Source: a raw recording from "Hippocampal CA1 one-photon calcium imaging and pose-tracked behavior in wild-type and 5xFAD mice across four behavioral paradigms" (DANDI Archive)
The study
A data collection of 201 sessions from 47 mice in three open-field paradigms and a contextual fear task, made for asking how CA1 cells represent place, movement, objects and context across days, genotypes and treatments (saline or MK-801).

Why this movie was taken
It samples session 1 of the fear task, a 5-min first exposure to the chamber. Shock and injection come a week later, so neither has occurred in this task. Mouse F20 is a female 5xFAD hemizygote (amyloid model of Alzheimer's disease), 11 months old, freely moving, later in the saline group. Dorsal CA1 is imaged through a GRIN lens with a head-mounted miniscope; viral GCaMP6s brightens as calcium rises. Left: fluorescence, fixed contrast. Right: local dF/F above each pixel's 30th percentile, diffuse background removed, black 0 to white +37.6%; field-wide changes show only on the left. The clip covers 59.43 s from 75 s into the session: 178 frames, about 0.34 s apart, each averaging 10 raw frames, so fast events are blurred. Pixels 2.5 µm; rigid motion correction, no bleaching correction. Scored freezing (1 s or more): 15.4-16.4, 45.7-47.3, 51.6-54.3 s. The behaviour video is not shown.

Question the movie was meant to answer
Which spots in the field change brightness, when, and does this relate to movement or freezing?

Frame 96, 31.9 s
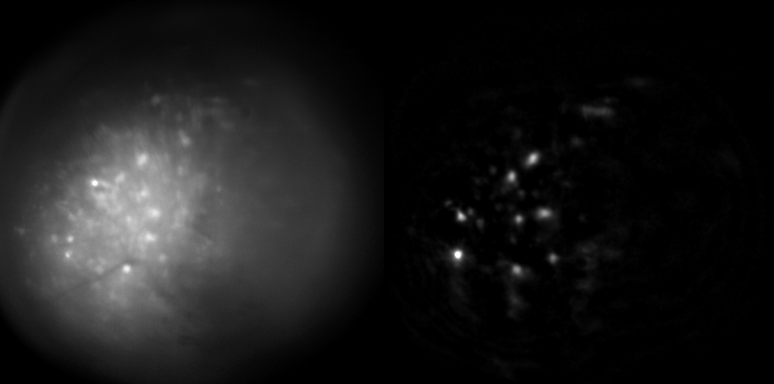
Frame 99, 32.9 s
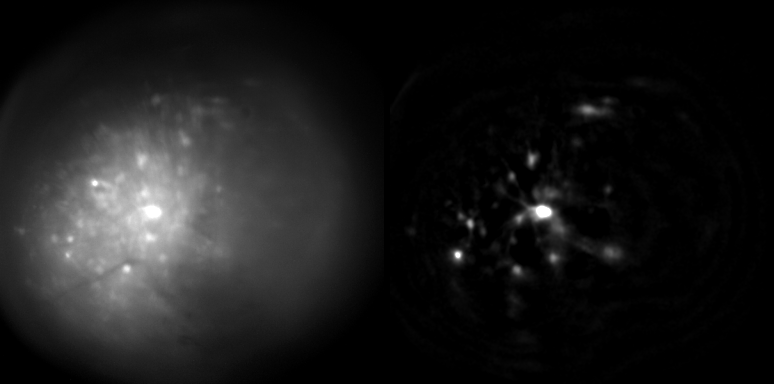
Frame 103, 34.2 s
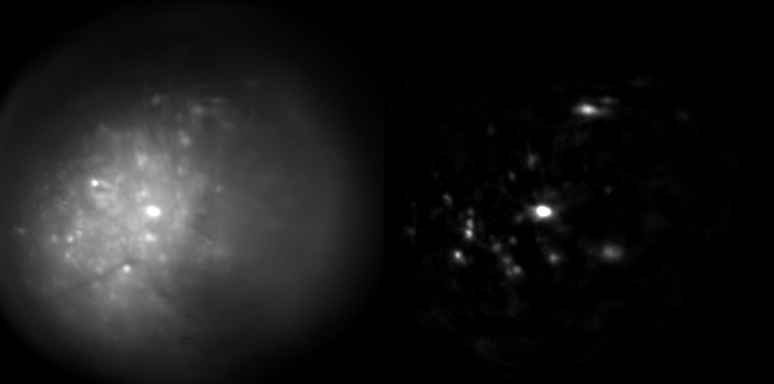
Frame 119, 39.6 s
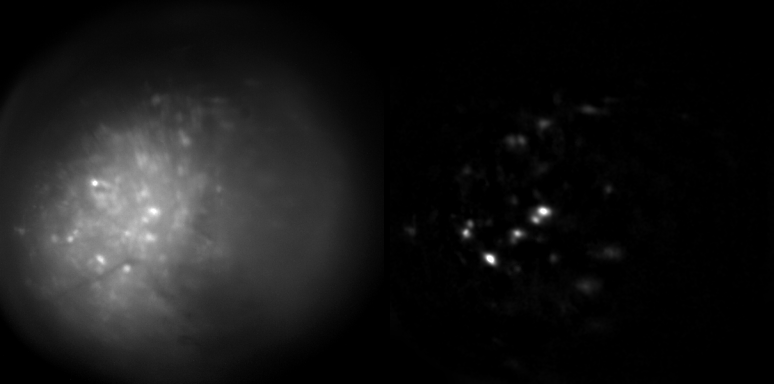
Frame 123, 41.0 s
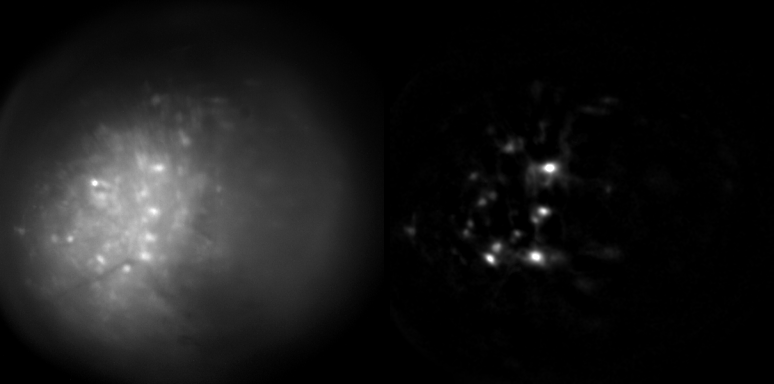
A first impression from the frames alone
A neuron with no clear event before about 31 s has its largest cell-wide event, then stays recurrently active. Seen: I find no clear event centred on this soma in the sampled frames before about 30.9 s; the central spots at 1.7, 13.4 and 25.5 s lie at offset positions. It then holds a moderate level, erupts at 32.2-32.9 s with extensive dendrites, and is raised or re-engaged for the rest of the clip (42.0 and 53.7-54.1 s), with much less dendritic spread in those later events. Established: in CA1, dendritic plateau potentials can induce new place fields after which the cell fires recurrently. Inference: the order of quiet, one large dendritic event, then repeated activity is what such an induction would look like in a new chamber. Somatic calcium and a single clip without position cannot establish it.

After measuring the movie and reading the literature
Late-starting CA1 cell, blended sources; induction untested
One hippocampal cell bursts strongly about 32 s into the clip and again later, but two smaller flashes just before it come from slightly different spots, its late-then-largest pattern is no more common than chance across the movies, and nothing here can show whether a place memory was formed.

The decisive tests could not be run: the clip has no position and covers 60 s of a 5-min session. Whether a place field was induced is untested.

What is seen is one CA1 cell, quiet for 25 s, bursting at 32.2 s with visible processes and again at about 42 and 54 s. Between bursts much of the raised level is slow decay.

The lead-up differs from the first account. A compact event at 26.2 s was missed, and the 'moderate level' at 30.9-31.9 s is displaced. The 32.2 and 54 s bursts share a centre; the two earlier events lie about 3 px away. When I added the 54 s burst shape to 64 quiet difference images, the fit never moved more than 0.53 px, so 0 of 64 reach the observed 2.85-3.24 px. I infer overlapping cells in a one-photon projection, which sums depths. Another compartment of the same cell remains possible, and shifts of this size occur at 5 of 14 repeat sites. Unmixing starts the main cell at 32.2 s but is imperfect, and it assigned the 26.2 s event to the main cell. If both early events are other cells, the reader's claim of a first event in a quiet cell survives, moved to 32.2 s.

The 32 s halo is the widest: 15 units against 7 and 5. But one dendrite point rises as much at 54 s as at 32 s, and the soma is clipped in all three bursts, so 'largest' and 'less dendritic spread' are only partly shown.

The order is not special across movies. Late-and-largest-first holds in 29 of 131 multi-event regions in five first-exposure clips; shuffles expect 23.0 (p 0.096). Unsaturated it is 21 of 108 against 19.4. The four other clips give 21 of 112 against 19.6. Against my reading, this movie alone has 8 of 19 against 3.4 (p 0.010, uncorrected), dropping to 3 of 12 against 2.1 without clipped regions. The forward order also exceeds the reversed one, 29 to 10.

Processing: averaging ten frames blurs order within 0.34 s but not the 1 s gap between the displaced step and the burst. Display clipping hides peak size. Motion is at most 0.25 px. The 60 s excerpt could make a cell active earlier in the session look newly recruited. The 54 s burst starts in scored freezing, which does not fit a running traversal but does not exclude place firing.

Nearest opened paper: PMC12483510, with position, finds several routes to new fields and bursts that form none. Delayed tuning in novelty is ordinary (PMC8775446). Nothing new is established.

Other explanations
1. Plateau-driven place-field induction, about 10%. For: quiet 25 s, then a big burst with dendrites, then recurrence; if the displaced events are other cells, the main cell's first event really is at 32.2 s, which helps this rival. Against: pattern at chance in the four other first-exposure movies; last burst starts while freezing. Position and earlier session untested.
2. Overlapping source makes the 30.9-31.9 s 'moderate level', about 80%. For: 0 of 64 injections reach the offset; 7 of 14 repeat sites stay within 0.4 px. Against: another compartment of the same cell is possible; 5 of 14 sites shift 2.6-3.8 px, so such shifts are common here; I did not measure isolation of those sites; source B keeps a nonzero weight later and the neighbour goes to about -10, so unmixing is imperfect.
3. The 26.2 s event is not the main soma, about 65%. For: 0 of 64. Against: without its own template the unmixing assigned it to A (14 vs 2), and it is joined to a beaded process that could be this cell's dendrite; the bead also lights at about 4, 14, 21 and 30 s without the soma.
4. Smaller later spread is just a smaller or less visible burst: likely, but clipping prevents the ratio test.
5. Motion, focus, splice: field shift no more than 0.25 px; not supported.
6. Amyloid hyperactivity: not testable on one cell; the two wild-type movies have 2/15 and 8/47.

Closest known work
Nearest: PMC12483510 (opened, selected passages): two-photon CA1 imaging; new place fields form with BTSP-like and non-BTSP-like calcium dynamics, also in a novel environment, and robust burst-like somatic activity often fails to form one. Same: sudden large event, then recurrence. Differs: laps and position, head-fixed, many cells. Nothing established here is new relative to it.
PMC8775446 (opened, selected passages): miniscope, novel track; 25% of fields at first visit, mean tuning latency 247 s. Same: freely moving, delayed onset ordinary. Differs: position tracked, no dendrites.
PMC12405281 (opened, selected passages): one-photon CA1 in 5xFAD fear conditioning; GCaMP6f; no such sequence in the passages read.
PMC13247236 (abstract only): plateau-like events form odour responses.
PMC9793868 (abstract only): CA1 imaging in the pre-exposure task, about anaesthesia.

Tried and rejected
- An apparent excess of forward over reversed order is not claimed as a novelty effect: the shuffle that keeps each clip's onset times gives p 0.096 pooled and 0.36 unsaturated, with one non-novel control movie.
- 'First event largest' in unsaturated ROIs is 43/108 across the five first-exposure clips, 44.5 expected from 1/n (summed).
- Soma amplitudes at 32, 42 and 54 s: not comparable, clipped.
- Fits at frames 98-102 and 126-128 have x errors of 0.85-1 px, so the 42 s burst cannot be assigned to one source; the neighbour fires with it.
- Automatic onset detection found this cell only at frames 97, 116 and 162, missing 79 and 125, so ROI counts undercount events.
- Footprint correlations in a check are distorted by clipping; a second landmark fit in a check wandered and was ignored.

